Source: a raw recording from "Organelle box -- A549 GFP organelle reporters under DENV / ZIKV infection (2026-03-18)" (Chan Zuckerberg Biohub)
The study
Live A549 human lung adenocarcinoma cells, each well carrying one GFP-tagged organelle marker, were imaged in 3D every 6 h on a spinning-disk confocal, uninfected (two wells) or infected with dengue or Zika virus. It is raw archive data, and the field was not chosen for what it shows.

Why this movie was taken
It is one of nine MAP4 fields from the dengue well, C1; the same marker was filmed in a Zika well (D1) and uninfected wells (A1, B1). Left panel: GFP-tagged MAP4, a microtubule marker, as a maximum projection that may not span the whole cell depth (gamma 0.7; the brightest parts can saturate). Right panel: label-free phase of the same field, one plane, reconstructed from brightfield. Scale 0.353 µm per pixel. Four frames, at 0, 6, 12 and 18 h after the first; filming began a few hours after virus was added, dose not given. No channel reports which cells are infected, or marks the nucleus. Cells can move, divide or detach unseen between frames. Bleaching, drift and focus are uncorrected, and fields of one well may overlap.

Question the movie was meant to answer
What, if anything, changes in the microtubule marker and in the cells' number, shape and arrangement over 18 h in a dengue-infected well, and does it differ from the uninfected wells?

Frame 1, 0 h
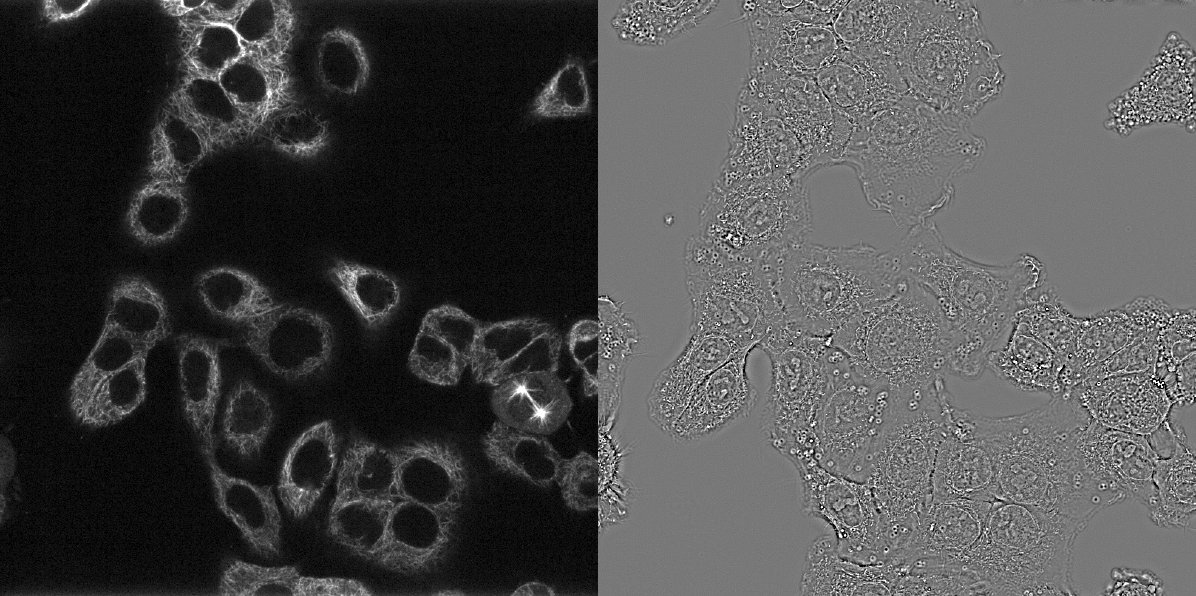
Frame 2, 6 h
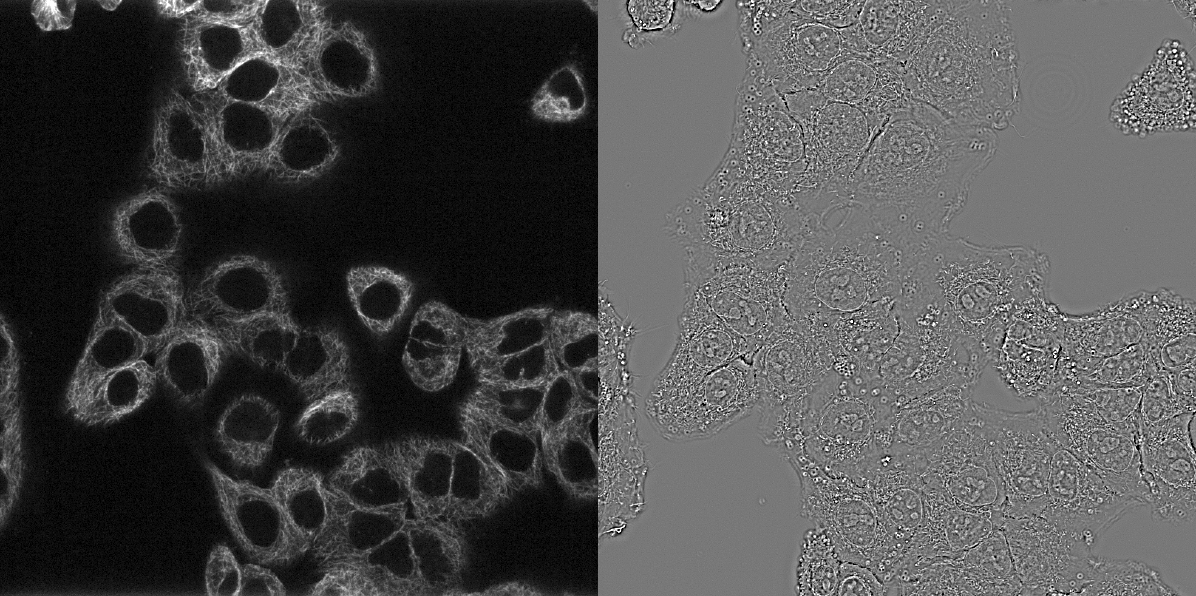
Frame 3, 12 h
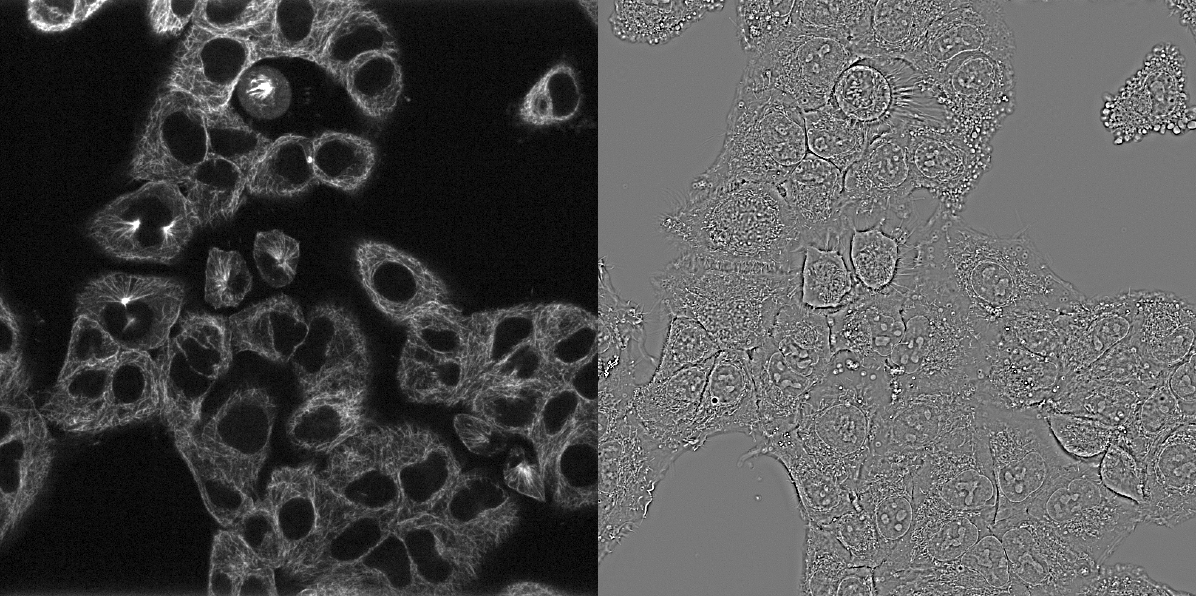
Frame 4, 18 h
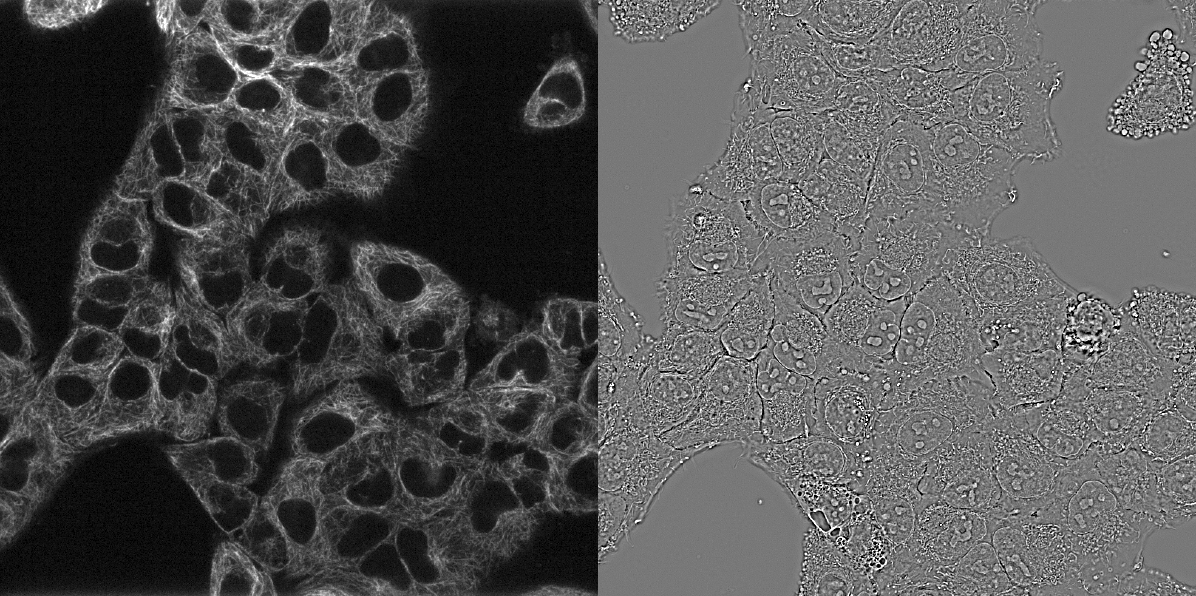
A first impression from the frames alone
Kidney-shaped nuclei cupped around rounded, filament-rimmed zones of sparse MAP4, without a visible aster in them. At 18 h several nuclei bend around a rounded zone where MAP4 is finer and dimmer but not absent, bounded by curved filaments. Known work describes dengue and Zika replication compartments that displace the nucleus and rearrange the cytoskeleton, though later for dengue. A Golgi/centrosome region is the main alternative, but the 12 h cells show that this imaging can resolve a microtubule focus, and no such focus is evident in these zones. That mildly favours a zone that pushes filaments aside, although interphase centrosomes are often weak and MAP4 can be low around them. Crowding and recent division remain strong alternatives, and a second dengue field showed few indented nuclei.

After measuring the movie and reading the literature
Round microtubule-rimmed zones dent nuclei in virus-infected wells
At the last time point, 22 of 68 cells scored in three dengue or Zika fields, against 2 of 68 in three uninfected fields, showed a rounded grainy zone next to the nucleus that microtubules mostly go around, which resembles the virus factories already described for these viruses but was not tested with any virus stain.

No test here can show virus: there is no viral, ER, Golgi or centrosome label, no z-stack, and only one well per virus. What follows is a pattern seen in cells, plus an inferred identity.

The reader saw something real. At 18 h, cells in the dengue field carry a rounded zone beside a flattened or kidney-shaped nucleus. MAP4 inside is above nuclear level and below the typical cytoplasm, and rises towards its edge, though not always as a sharp rim. The phase image shows a granular disc there, without nuclear envelope or nucleoli. A partial-depth projection could exaggerate the sparse MAP4, but would not make the phase disc.

Indented nuclei by themselves are ordinary: uninfected fields have nearly as many, often notched by a bright MAP4 cone. The rounded granular zone is what differs. In shuffled tiles at 18 h it was scored in 22 of 68 cells from infected wells (dengue 17/47, Zika 5/21) and 2 of 68 uninfected cells. A second, rotated set agreed on 30 of 32 shared tiles and put the onset late: dengue 0/24 at 6 h, 2/24 at 12 h, 8/24 at 18 h. Scoring was not fully blind, and cells in a field are not independent.

Infected fields were more crowded, so I matched local cell cover. In the most crowded surroundings zones were in 15/42 infected and 0/12 uninfected cells; at intermediate cover 5/24 and 2/27, no clear difference. Within infected fields, cover did not predict zones. Crowding is therefore weakened, not excluded. Division could contribute in the main field; only one of seven DENV_5 zone cells could be followed, and its zone grew from 12 to 18 h without apparent division.

The best explanation, about 80%, is the flavivirus replication compartment. PMC8699624 describes this arrangement in another cell line: Zika gathers the ER into a compact body, the nucleus becomes bean-shaped, and microtubules cage it and cluster in its core with the centrosome; DENV-2 makes similar bodies. Live ER imaging shows perinuclear compartments for Zika and dengue. The reader's contrast between a Golgi/centrosome region and a viral zone is partly false, since the published viroplasm holds both. A missing aster is not evidence for virus, and one DENV_5 zone has a star-like focus.

What remains new is modest: a live MAP4 and label-free view in A549 cells of a dengue well within about a day, where that paper gives 48 h for mature dengue viroplasms. Whether these are dengue compartments needs dsRNA or NS3 staining and density-matched uninfected fields.

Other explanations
1. Ordinary Golgi/centrosome area (about 10% as the whole explanation). For: uninfected nuclei are indented too, often by a bright MAP4 cone; a star-like focus in one DENV_5 zone; the published viroplasm contains centrosome and Golgi, so lack of an aster does not favour virus. Against: the rounded granular zone is rare in controls (2/68).
2. Crowding (about 5% alone). For: infected fields had more cell cover (filled cover 0.64, 0.81, 0.47 against 0.37-0.39); the difference is not clear at cover 0.6-0.8. Against: 15/42 against 0/12 at cover >=0.8; within infected fields cover does not differ between cells with and without zones (p 0.5); DENV_5 at 12 h had 0.60 simple cover but 1/12 zones.
3. Recent division (about 4% alone). For: two prophase-like cells at 12 h lie where zone-bearing cells lie at 18 h. Against: one DENV_5 cell shows a zone with no apparent division, but only 1 of 7 DENV_5 zone cells could be followed. A count of bright saturated spots was as high in one uninfected field as in infected ones; it is an unvalidated proxy for mitosis.
4. Projection, focus or display artefact (about 1%). A partial-depth projection could make MAP4 look sparse or a rim look sharper, and I had no z-stack. It would not by itself make the granular disc in the separate single-plane phase image.
5. An aggresome or other stress response; reported in A549 for Zika and West Nile (abstract only), and possibly part of the same structure.

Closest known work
Nearest: PMC8699624 (opened). Zika in SNB19 cells forms a toroidal or spherical perinuclear viroplasm; the nucleus becomes 'bean-like'; microtubules form a cage around it and a cluster in its core with the centrosome; DENV-2 forms similar viroplasms, mature at 48 h. The captions of Figures 1 and 2 suggest this structure. Differs: fixed stains for the cage, which was examined for Zika; another cell line; later dengue timing.
PMC10754076 (opened): live ER imaging in HeLa; Zika compartments converge beside the nucleus at about 16-28 h, dengue also perinuclear. Differs: ER marker; movement independent of microtubules.
PMC11891074 (opened): review; vimentin cages for dengue and Zika, microtubule cages rare, citing one Zika study (Cortese 2017, not opened).
PMC9640912 (opened): live U2OS; dengue protease signal from about 8 h and perinuclear ER growth in the first day.
PMC13288479 (abstract only): Zika and West Nile vesicles cluster on one side of the nucleus in A549; microtubule acetylation, aggresomes.

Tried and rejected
Results that went against or did not help: nuclear solidity did not separate infected from uninfected fields; an automatic detector of grainy intermediate-dim discs gave similar counts everywhere and did not isolate zones visible by eye, so neither supports nor refutes; phase SD did not separate zone from nucleus; neighbour counts showed no consistent trend; no clear infected/uninfected difference at local cover 0.6-0.8; DENV_5 fell from 9/22 to 2/12 between scoring rounds, different samples; only 1 of 7 DENV_5 zone cells could be followed back. I withdrew a statement that control mitoses are not followed by zones: I did not test it. 9 of 10 searches used.

